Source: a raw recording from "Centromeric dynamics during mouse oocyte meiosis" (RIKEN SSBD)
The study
The collection holds confocal time-lapses of mouse oocytes on SUMO, PIAS ligases, Sgo2 and PP2A at centromeres, and on centromeric cohesion. In this group, dominant-negative PIAS is tethered to kinetochores by fusion to CENP-C through a Rec8 fragment, in versions named as cleavable or non-cleavable.

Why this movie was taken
It is one of several recordings of the two versions, apparently for comparison; it was not chosen for what it shows. The caption gives this oocyte the non-cleavable version, mNeonGreen-PIAS(dn)-Rec8f(nc)-CENP-C; the file name says only "mut". Left: fluorescence, a maximum projection of 10 planes 2.6 µm apart; green is the fusion, magenta is H2B-mCherry (chromosomes). Right: transmitted light, middle plane only. 161 frames, about 5.86 min apart, 0 to 937.1 min; 0.119 µm per pixel, 30 µm field. The starting stage and any treatment times are not recorded. Two frames are black (missing). Whole-field jumps are probably re-centring. Images are smoothed, gamma 0.8, with fixed contrast per channel; a weak channel can show mostly background, and bleaching is uncorrected. Depth is lost in the projection.

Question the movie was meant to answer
In an oocyte expressing this fusion, how do the chromosomes and the green signal change in arrangement, position and brightness over time, and when?

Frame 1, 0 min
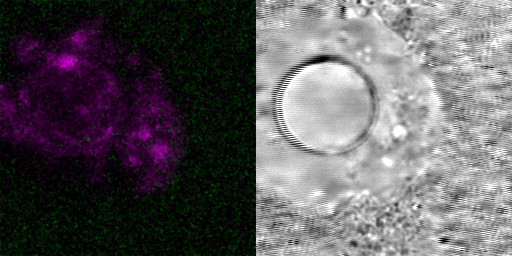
This is a fully grown mouse oocyte held in meiotic prophase I. Its germinal vesicle, the large nucleus, still appears intact: a smooth nucleoplasm bordered by granular cytoplasm and enclosing one big, round nucleolus about 12 µm across. H2B-mCherry shows uncondensed chromatin, with a faint rim around the nucleolus, a bright clump on its surface and further diffuse clumps toward the nuclear periphery. The bright clumps are probably heterochromatin, but no individual bivalents can be made out.

On resuming meiosis, such an oocyte normally breaks down its nucleus, condenses 20 bivalents and aligns them on a spindle. Separase then cleaves Rec8 cohesin along the chromosome arms, so homologues part and one set leaves in a polar body, while Sgo2–PP2A protects centromeric Rec8 and keeps sister chromatids paired until meiosis II.

Here CENP-C should carry dominant-negative PIAS to kinetochores, opposing SUMO ligase activity there. A cleavable Rec8 linker would let separase release PIAS; the captioned non-cleavable version should retain it beyond anaphase I. The comparison therefore probably tests when centromeric PIAS activity matters.

The fusion forms no clear foci above noise yet. It may be poorly expressed so far, or too dispersed to detect, so its kinetochore loading cannot be judged.

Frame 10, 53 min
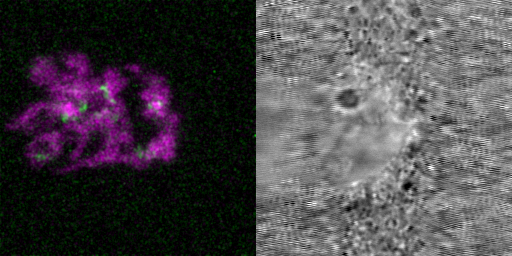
The oocyte has resumed meiosis and is breaking down its germinal vesicle. The nucleus stays smooth-edged, with its nucleolus, through 41 min. By 47 min the large nucleolus is gone from the middle plane and the boundary is irregular, and by 53 min granular cytoplasm presses in on a shrunken clear area. CDK1 activation probably drives this, dismantling the lamina and nucleolus. The small dark sphere could be a nucleolar remnant or a vesicle.

Chromatin begins to condense while the nucleolus is still present: between 35 and 47 min, diffuse H2B-mCherry becomes brighter, thick strands, drawn closer together by 53 min but not yet separate bivalents.

The fusion appears abruptly, at most a faint trace at 47 min and clear at 53 min, as a few clusters on or beside bright H2B clumps. This fits CENP-C targeting to centromeres still grouped at heterochromatin. Its speed suggests that protein previously kept in the cytoplasm gained access when the envelope opened; new synthesis alone seems too slow, although cell-cycle-regulated binding is possible.

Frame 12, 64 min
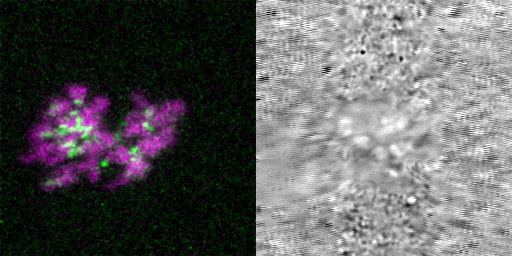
The oocyte is now loading the fusion onto its centromeres broadly, while the chromosomes condense into discrete bodies. From about half a dozen faint clusters at 53 min, the fusion spreads to many more and brighter foci by 59 min, and by 64 min they crowd inside the larger chromatin group. Bleaching cannot explain a gain; continued recruitment after nuclear opening fits, though closer packing also sums signal in the projection.

H2B-mCherry strands shorten into thick, blunt lobes, probably bivalents or their arms, gathered into two loosely joined groups. Many foci lie deep to the protruding lobes, suggesting centromeres inward and arms outward. Early microtubules or actin could be drawing chromosomes together, but neither is labelled. One bright focus has little H2B around it, so it may be an aggregate rather than a kinetochore.

The clear nuclear remnant has largely lost its outline, consistent with envelope breakdown finishing. The small sphere changes contrast, then leaves the plane, so its identity stays open.

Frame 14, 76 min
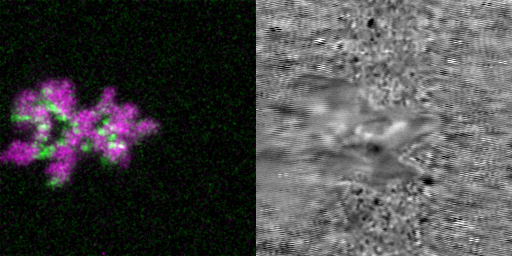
The oocyte is rearranging its condensing chromosomes in what looks like early prometaphase, with centromeres turning inward and arms outward. The two groups become linked by a broader chromatin bridge, though the whole set still spans about 19 µm, so this is reorganisation rather than overall compaction. By 76 min the larger group has opened around a small H2B-poor hollow lined by fusion foci, with blunt lobes radiating away; not all foci are internal, as one sits at a lobe tip. In other mouse oocytes, chromosomes collect on the surface of an early microtubule ball with arms outward, which probably explains this, but tubulin is unlabelled and the hollow appears in one frame only.

The fusion stays on these foci without a clear further rise, suggesting loading is slowing. The isolated focus cannot be followed, so neither aggregate nor kinetochore is settled.

A correction: the former nuclear region has not filled in, since a smooth, granule-poor zone still surrounds the chromosomes.

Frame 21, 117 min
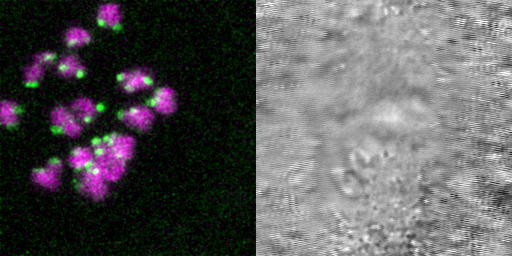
The oocyte is separating its chromosomes into individual bivalents and spreading them apart, still in prometaphase. The hollow persists and widens from 82 to 94 min, with many fusion foci facing it. This strengthens the earlier idea of an expanding microtubule ball pushing chromosomes outward, though tubulin remains unlabelled. By 105 min the mass has broken into compact bodies. At 117 min about ten stand alone beside an unresolved cluster; some probably lie outside the field, so 20 bivalents cannot be confirmed.

The fusion now forms crisper dots without clear overall brightening or visible spread along the arms, as expected for CENP-C targeting. Several bivalents carry foci at opposite ends, fitting homologous centromeres held apart while chiasmata join the arms; others show both foci on one side. Stable bi-orientation is therefore not established, and no metaphase plate has formed.

The smooth zone keeps a sharp, lobed outline at 94 min, lost by 105 min: perhaps envelope remnants dispersing, although a focus change could contribute. Envelope clearance may thus have finished later than I suggested at 64 min.

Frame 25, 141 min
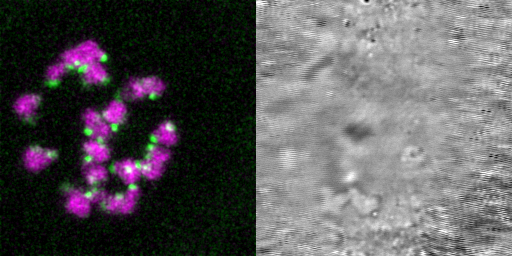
The oocyte is still in prometaphase, and its last crowded bivalents are now dispersing. The cluster holds together through 123 min with many fusion foci on it, loosens at 129 min, and by 141 min has opened into a chain of bivalents curving around a chromatin-poor space. The change is not simply outward: several bivalents nearby gather into an arc between 123 and 141 min, and the whole set spans slightly less than at 117 min.

Many foci on the arc and the curved chain face these empty spaces. In other mouse oocytes, bivalents slide over the microtubule ball and collect in a belt around the forming spindle; this could be an early version, but tubulin is unlabelled and depth is projected.

Some bivalents carry foci at opposite ends, but their axes point in different directions, so there is no common spindle axis or plate yet. The fusion stays punctate without clear brightness change, suggesting stable centromeric retention. All visible chromosomes now fit in the field, yet only about 15 bodies are separable, so overlap probably hides others.

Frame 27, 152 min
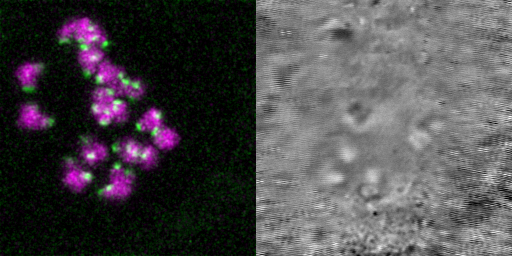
The oocyte is still in prometaphase, moving its bivalents individually and regrouping them rather than lining them up. By 146 min the curved chain has broken: its lowest bivalent stays with the neighbours below, while the others move toward bivalents across the space they had bordered. By 152 min these form a compact cluster rich in fusion foci, joined to the upper group by a new oblique chain, and the nearby arc has opened. This weakens my idea of an early belt at 141 min, since that arrangement lasted only minutes.

Bivalents changing neighbours over micrometres within 6 min probably reflect kinesin- or dynein-driven sliding and transient kinetochore attachments, though changing depth could mimic some contacts. In transmitted light, several lower bivalents coincide with bright patches and the central cluster with a dark one, suggesting different depths.

The set has not compacted, and bivalent axes remain mixed. The fusion stays punctate, so centromeric retention continues while chromosomes move.

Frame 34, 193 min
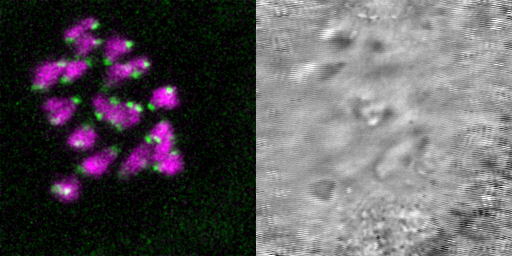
The oocyte is beginning to orient its bivalents along a shared axis, probably because a bipolar spindle is forming and pulling homologous kinetochores apart. At 164 min the axes are still mixed. By 176 min two stretched bivalents lie side by side near the lower edge of the set, with fusion foci at their ends, and they keep that oblique orientation through 182 min. By 193 min several bivalents elsewhere lie roughly parallel to it, many with foci at opposite ends. Elongation across chiasmata fits opposing tension, but tubulin is unlabelled and an elongated shape alone does not prove stable attachment.

Biorientation is incomplete: the central group and the crowded group beside it still hold overlapping bivalents with mixed foci. Nor has alignment followed, since the set still spans about 21 µm with no plate. Axis orientation is therefore emerging before congression.

The fusion stays in discrete foci but is slowly declining: its summed centromeric signal falls by about a fifth over this interval, and by over 40% since about 94 min, while H2B-mCherry does not fall. Net unloading from centromeres would do this; bleaching of stably bound fusion is the alternative. The PIAS(dn) that remains has not visibly prevented this reorientation.

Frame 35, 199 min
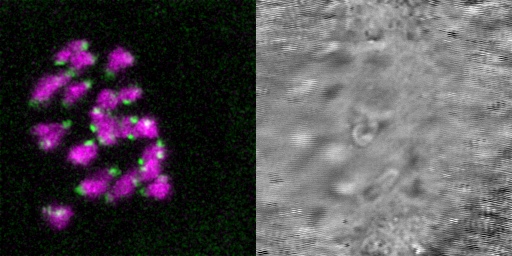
The oocyte is still in prometaphase, extending the shared orientation to more bivalents while moving some of them inward, as expected if a bipolar spindle is gaining hold of them. Two bivalents that touched at 193 min on the flank now lie apart and nearly parallel, each stretched with fusion foci near both ends. The pair near the lower edge keeps the same tilt, which makes lasting tension more likely than a passing rotation.

Judged against its neighbours, one solitary bivalent has moved about 1.5 µm to join the central group, and an elongated one above has closed in by a similar amount. Microtubule sliding or kinetochore-driven congression could do this. It is not coordinated, since another bivalent drifts outward, the lowest stays isolated and the set still spans about 22 µm. The enlarged central group has one pair of foci facing across a different axis, so biorientation remains incomplete.

The fusion stays punctate, with no clear loss from centromeres.

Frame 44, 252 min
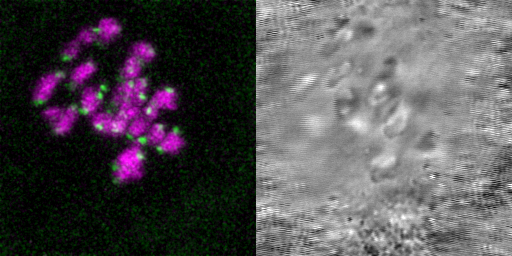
The oocyte is recapturing its outlying bivalent and drawing its chromosomes into a more continuous group, but prometaphase is not over. The lowest bivalent drifts farther out by 211 min, stretching the set to about 25 µm, then closes about 5 µm on its nearest neighbours by 223 min and touches them. Such directed movement fits microtubule capture with dynein- or kinesin-driven transport, though tubulin is unlabelled. The bright, compact lowest body at 252 min may be this bivalent overlapping a neighbour.

The central and adjacent groups, separate at 211 min, merge into one crowd by 246 min, and the set shortens to about 20 µm with little narrowing. The flanking bivalents overlap at 223 min, then separate again but keep the shared tilt, many with fusion foci at opposite ends. A lasting spindle axis is therefore more likely. However, they remain beside the crowd, whose foci are mixed, so congression is partial and no plate exists.

The fusion remains punctate at centromeres but keeps weakening, its summed signal down by another fifth since 199 min with H2B falling less. About 200 min after nuclear breakdown, an unfinished plate is not in itself evidence of a PIAS(dn) defect.

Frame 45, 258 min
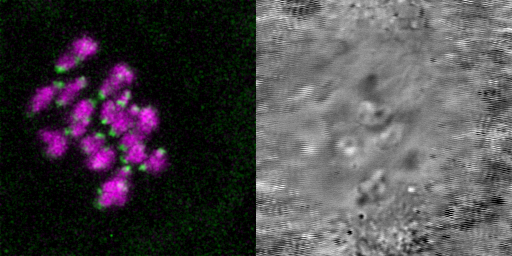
The oocyte loosens its central crowd within 6 min, so the merger I described by 252 min was temporary or partly overlap in the projection. Gaps open between the central bivalents, and several fusion foci now border a chromatin-poor space. One bivalent group beside it separates from the central column. Continued microtubule sliding or kinetochore reattachment, with some rotation in depth, probably explains this, though tubulin is unlabelled.

The flanking bivalents keep their shared tilt, and the elongated one above the crowd follows it, with a focus at its lower end, which again favours a persistent spindle axis. Relative to its neighbours, the bright lowest body lags outward by about 1 µm. A focus-tipped strand still reaches back toward the crowd, as if its centromere were being pulled inward. Its several foci support overlap of two bivalents without proving it.

The set remains about 20 µm long, with no plate. Its overall shift could be drift or re-centring. The fusion stays on centromeric foci without clear loss.

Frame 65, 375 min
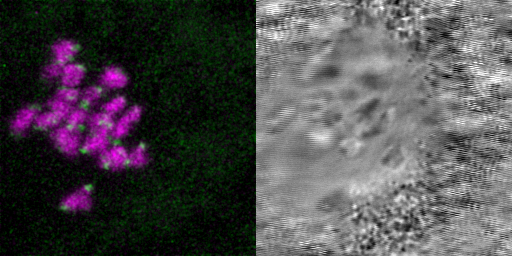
The oocyte comes close to forming a metaphase plate, then loses much of that order. By 275 min most bivalents share one oblique axis, and by 299 min they lie stretched and parallel in a loose band across it, many with fusion foci at opposite ends. This strongly supports homologues being pulled toward opposite poles. Faint streaks in the smooth zone at 316–334 min are probably spindle fibres, though tubulin is unlabelled.

The main group tightens into a crowded band by 334 min, with some bivalents outside it, but has loosened again by 357 min. At 375 min some axes are mixed and one bivalent, apart from the group since about 357 min, sits several micrometres away with foci at both ends. Spindle rotation in depth could exaggerate this spreading; unstable attachments or weak congression are alternatives. Blaming PIAS(dn) would need a control.

Bivalents remain joined, so anaphase has not begun. The fusion stays centromeric, but its summed signal falls by about 40% between 258 and 375 min while H2B-mCherry loses less than a tenth and a diffuse haze of fusion in the cytoplasm grows by more than half. Centromeres are therefore probably losing bound fusion while the soluble pool grows; loss of focus is unlikely with H2B so steady, but bleaching of stably bound molecules cannot be excluded.

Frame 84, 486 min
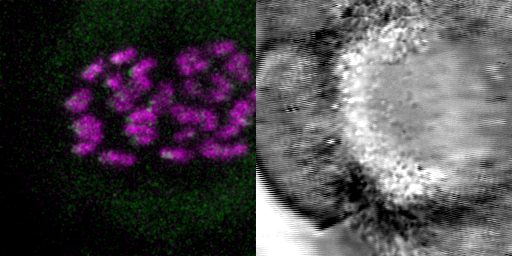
The oocyte has very probably entered anaphase I, its homologues parting between 474 and 486 min, about 7 h after nuclear breakdown and within the usual range. One loose crowd of thick, joined bivalents has given way to two broad, partly ring-like groups of smaller, often rod-shaped bodies, one cut off by the field edge. Separase cleaving arm Rec8 probably explains this. The narrow gap and open rings suggest a tilted spindle, though disorderly separation remains possible.

No compact plate preceded it. The isolated bivalent approached its neighbours by 392 min, moved off, and rejoined only by about 451 min, though the set was more evenly tilted by 474 min.

The fusion's foci weaken steadily rather than suddenly, losing about a third of their summed signal between 375 and 469 min while H2B holds. By then they retain roughly a seventh of the signal they carried at 88–100 min, so most of the decline preceded anaphase and cannot be separase cutting the linker. A non-cleavable linker would not prevent turnover of the CENP-C end, nor bleaching. At 486 min foci are still clear on the group nearer the oocyte's edge and faint on the other, which probably lies deeper.

The oocyte's edge is now visible with an indentation beside a lobe, but most chromosomes lie outside that lobe, so polar body extrusion is unproven.

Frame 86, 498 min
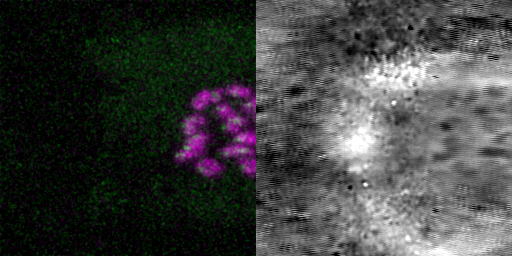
The oocyte is probably completing anaphase I, with its homologue sets now moving well apart. The ring-like set next to the lobe keeps much of its arrangement and about a 12 µm breadth. The other set, less than about 2 µm away at 486 min, has gone by 492 min, leaving at least 7 µm of chromosome-free space. Loss of arm cohesion followed by spindle elongation could achieve this, and in other mouse oocytes anaphase is fast enough. The set that remains carries about 55% of the H2B-mCherry signal present before anaphase, roughly what half the chromosomes should carry. Its partner may have left the field or the imaged depth, so exact segregation cannot be judged.

By 498 min the remaining set keeps its internal spacing while shifting about 10 µm as a whole, probably from re-centring or oocyte movement.

Fusion foci still sit on several of its bodies, about as bright at 492 min as just before anaphase. Some fusion is therefore retained through homologue separation. That fits a non-cleavable linker but is weak evidence for it, because foci also persist at this stage in oocytes of this group carrying the cleavable version. The lobe's outline is lost, so polar body extrusion remains unproven.

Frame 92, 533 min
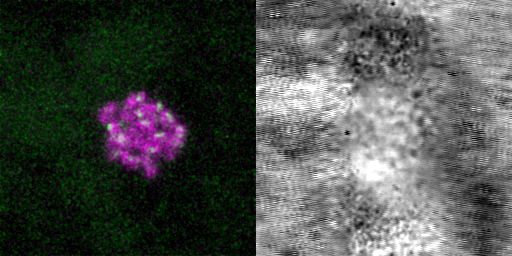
The oocyte is packing its remaining chromosome set together, probably as it enters interkinesis, the short pause between anaphase I and meiosis II. At 498 min the bodies formed an open ring with chromatin-free gaps. By 515 min they touch, and from 521 to 533 min they hold a nearly round, filled disc about 10 µm across while moving as a unit, so the packing was quick and then stable. In other mouse oocytes, chromosomes are most tightly gathered in interkinesis, reached about 40 min after anaphase onset (PMC6680117), which matches this timing. An early meiosis II plate seen end-on is less likely this soon. A smooth, granule-poor zone over the disc by 527 min would fit a spindle region, though tubulin is unlabelled.

The fusion now marks many sharp foci across the disc, about 40% brighter at their peaks than at 492 min while H2B gains much less. Centromeres have thus not only kept fusion past anaphase I but probably regained some, perhaps because falling CDK1 activity changes CENP-C binding; overlap of packed centromeres may add to it. Oocytes carrying the cleavable version brighten at this stage too, so this does not report whether the linker was cut. The partner set has not reappeared, and no polar body boundary is resolved, so which cell holds this set is unproven.

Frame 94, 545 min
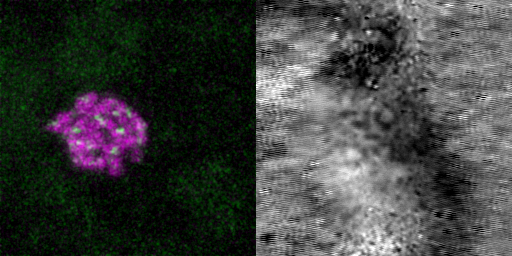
The oocyte keeps its chromosome set packed, but one chromosome is being drawn out of the edge. A blunt lobe at 533 min becomes pointed by 539 min and reaches about 2–3 µm beyond the disc at 545 min, with a faint fusion focus near its tip. A centromere leading a tapered arm suggests microtubules pulling through the kinetochore, so the spindle, whether late anaphase or early meiosis II, probably still exerts force. A chromosome rotating into the projection could look similar. Another lobe on the lower edge changes much less, so this is local rather than general dispersal.

Meanwhile the set, still about 10 µm across, shifts about 5 µm as a unit. The granular cytoplasm shifts less, so the chromosomes may really be moving through it, but changing focus leaves this uncertain.

The fusion stays in discrete foci without clear loss, again fitting retention after anaphase I. Neither the partner set nor a polar body boundary is visible.

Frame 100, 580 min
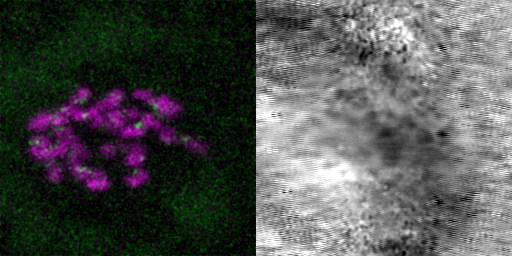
The oocyte is unpacking its chromosome set, probably leaving interkinesis for prometaphase II as a new spindle takes hold. The disc stays about 10–11 µm across through 556 min, with a gap appearing inside it, and loosens by 568 min. It then breaks up quickly into separate bodies, spanning about 17 µm by 574 min and 21 by 12 µm by 580 min. In other mouse oocytes, interkinesis lasts about 40 min and chromosomes then move toward the spindle poles before returning to the equator (PMC6680117), which would explain such directional spreading around a central hollow; tubulin is unlabelled and tilt may contribute.

The chromosome drawn out at 545 min rejoins the margin by 568 min, so that pull was transient. Another detaches on the opposite side, its fusion focus facing the set at 574 min and its arm trailing outward.

Fusion foci persist on many bodies, some paired, but they fade sharply as the set opens: between 556 and 580 min their summed signal falls by about 60% and peak brightness by a third, while H2B is unchanged. Unloading on entry into meiosis II, as CDK1 activity returns, could do this; unpacking of overlapping centromeres may contribute. Premature sister separation could also scatter chromosomes, but neither sister pairing nor chromosome number can be resolved here.

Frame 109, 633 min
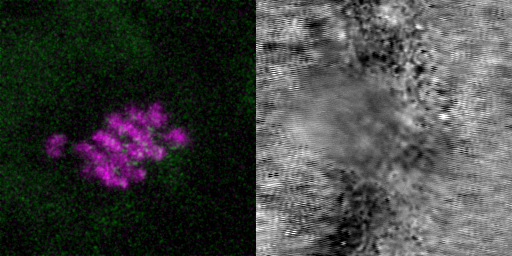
The oocyte finishes spreading its chromosomes, then gathers them again, as expected if a meiosis II spindle is forming and capturing them. The set spreads to about 25–28 µm by 586–597 min, and regathering then brings it to about 15 µm by 621 min. By then the chromosomes ring a clear centre, many fusion foci facing inward. A belt around the young spindle is one reading, but live tracking of other mouse oocytes found no equatorial ring in prometaphase II (PMC6680117), so projection may create it. By 633 min the ring has become a crowded mass about 13 by 10 µm, possibly an early plate seen obliquely. One body lies about 2 µm apart, probably uncongressed. Gathering within about 70 min of the disc loosening is close to the normal congression time in that study. The 533 min disc later dispersed, so this is not yet stable metaphase II.

At 597 min, roughly 15 bodies are separable, some with terminal or close-paired foci. This fits joined sisters and weakly disfavours wholesale sister separation, although overlap limits the count. The foci persist at about the low level reached by 580 min, so the earlier fading has levelled off.

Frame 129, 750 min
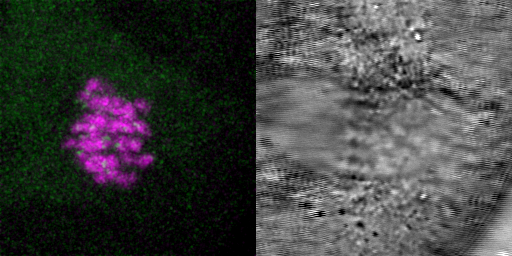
The oocyte now holds its chromosomes in a lasting but loose band, very probably on a bipolar spindle. By 674 min they form a band about 12 by 10 µm, and smooth, granule-poor zones flank both faces through 750 min. Spindle microtubules excluding organelles could explain this, though tubulin is unlabelled. The order is stronger than in the 533 min disc and supports my 633 min reading of an early plate.

Alignment remains imperfect: solitary bodies lie off different sides at 650 and 709 min. Between 720 and 732 min the band loses much of its order, broadening along the presumed spindle axis to about 14–15 µm as bodies pull out on one face and at one end, then recovers to about 11 µm by 750 min. Many chromosomes lie along that axis, some with a fusion focus at a pole-facing end. Metaphase II fits. Neither the partner set nor a polar body is confirmed, but the set kept only about 60% of the pre-anaphase H2B signal after homologues parted, so a failed first division is unlikely.

Foci persist at 750 min at about the level seen at 627 min, arguing against progressive loss. No anaphase is visible.

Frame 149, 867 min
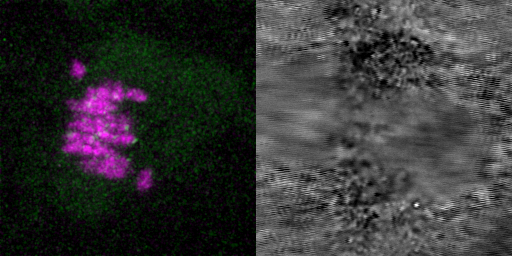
The oocyte holds its main chromosome set in metaphase II-like alignment, but does not keep every chromosome in it. Individual bodies leave the band's edge from about 779 min. One on the upper side stands off from 791–802 min, lies several micrometres off at 826–861 min and is somewhat closer by 867 min; another on the opposite side separates by 797 min and stays at or beyond the edge through 867 min. A third, beside the upper edge, detaches at 779 min and again around 814–826 min, and rejoins by 849–867 min. The two main outliers lie about 4–8 µm from the presumed equator, whereas other mouse oocytes keep metaphase II chromosomes within about 2 µm of it (PMC6680117). Unstable attachment and recapture could explain this, as could chromatids losing their sisters; no clear fusion foci on the lasting outliers identify their centromeres, and sister number is unresolved. It is not a constant effect of the fusion, since such outliers are rare or absent in other oocytes of this group.

The band broadens along the presumed spindle axis around 802–832 min, then narrows by about a fifth. Smooth zones still flank both faces, so the spindle probably persists. No chromosome sets part, consistent with the metaphase II arrest typical of unfertilised oocytes. Fusion foci stay weak but present at a steady level, supporting partial centromeric retention.

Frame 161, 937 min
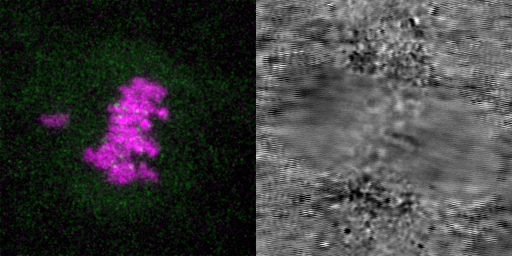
The oocyte ends the recording, about 7.5 h after anaphase I, still holding a metaphase II-like band while individual chromosomes keep escaping. The upper outlier of 867 min is back by 873 min and the lower one by 879 min, so those excursions were reversible. A body beside the upper end stands off at 873–879 min and touches the band by 884–890 min, when no outlier is visible. The band is then an orderly stack about 7 µm wide, its bodies mostly parallel to the presumed spindle axis.

That order partly fails. The band skews by 902 min as one body loosens at its lower edge, and at 908 min two bodies lie off opposite faces at once, one about 7 µm clear of the band and the other about 2 µm. The first remains about 5–6 µm off at 914–925 min; both are seen again at 931 min, and at 937 min only the opposite one remains, about 4 µm away. They are therefore two different bodies displaced toward opposite poles. Two unstably attached chromosomes would fit, and so would sister chromatids that had lost cohesion; their H2B signal, about 4% of the set each, does not separate one chromatid from one pair. Leaving the field or imaged depth could explain the disappearances.

Smooth zones still flank the band and no sets part, so arrest probably continues. Weak foci persist on the band, consistent with retention, but none is clear on the outliers.

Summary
After prophase I, this mouse oocyte very probably completed meiosis I and reached a metaphase II-like state. It dismantled its germinal vesicle between 41 and 53 min while condensing its chromatin, and the fusion appeared at centromeres as this happened. Bivalents separated by 117 min, then changed neighbours repeatedly. From about 193 min they increasingly shared an axis, with fusion foci at opposite ends, as expected when spindle microtubules pull homologous kinetochores apart while chiasmata resist. They formed a loose band at 299–334 min that later lost order.

Homologues very probably parted at 474–486 min, when separase normally cleaves arm Rec8. One set then left view; the one that stayed carried about 55–60% of the earlier H2B signal, roughly as expected for half the chromosomes, but polar body extrusion was not confirmed. It packed into a disc at 515–562 min, matching interkinesis, dispersed by 580–597 min in prometaphase II, and regathered into a band by 674 min. Smooth flanking zones suggest a spindle, although tubulin was unlabelled. Individual chromosomes kept leaving and apparently rejoining the band until 937 min, without a second anaphase.

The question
The movie answers this partly. Chromosome arrangement is clear through condensation (35–64 min), bivalent dispersal (117–141 min), partial alignment (258–334 min), packing (515–562 min) and the late band (674–937 min). The fusion is undetected at 0 min, clear at 53 min, and at its summed maximum at about 88–100 min. It stays centromeric but declines steadily through meiosis I, to roughly a seventh of that maximum by 469 min, while H2B falls far less and a cytoplasmic haze of fusion grows. Its foci brighten again at 521–556 min, fade within about 25 min as prometaphase II begins, and then stay weak but present to 937 min.

Foci remaining after anaphase I fit the captioned non-cleavable linker but do not verify it. The same decline, rebound and fading occur in two further non-cleavable and two cleavable oocytes. Peak focus brightness after anaphase was about 0.9–1.3 times its earlier level in the three non-cleavable oocytes and about 0.8 times in the two cleavable ones, only a hint of a difference. Bleaching is uncorrected, and a PIAS(dn) effect needs oocytes without it.

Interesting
1. Centromeric fusion follows the meiotic cycle: it loads within minutes of nuclear breakdown, wanes through meiosis I, rebounds in interkinesis and wanes again. The pattern is firm, shared by five oocytes; its cause is not. Envelope opening may start loading, and changing CDK1 activity may alter CENP-C binding, while bleaching may exaggerate the slow decline but cannot produce the rebound. Test with photobleaching recovery at each stage, CDK1 inhibition, and CENP-C without PIAS or Rec8.

2. Chromosomes repeatedly leave the late band, at 908 and 931 min toward opposite poles at once. Such outliers stood clear of the band in over half the late frames here, but were rare in one other non-cleavable oocyte and absent from another and from two cleavable ones, so they are not a constant effect of the fusion. Attachments may be unstable, or sisters may have separated early. Test with tubulin and kinetochore imaging, chromosome spreads, and fusions lacking PIAS(dn).

3. The diffuse haze in the fusion channel more than doubles between about 90 and 470 min while centromeric signal falls. Continued translation could enlarge a soluble pool; centromeric release or autofluorescence are alternatives. Confidence in the rise is fair, in its cause low. Test with uninjected oocytes, translation block, bleach-corrected stacks, and immunoblots for cleavage.

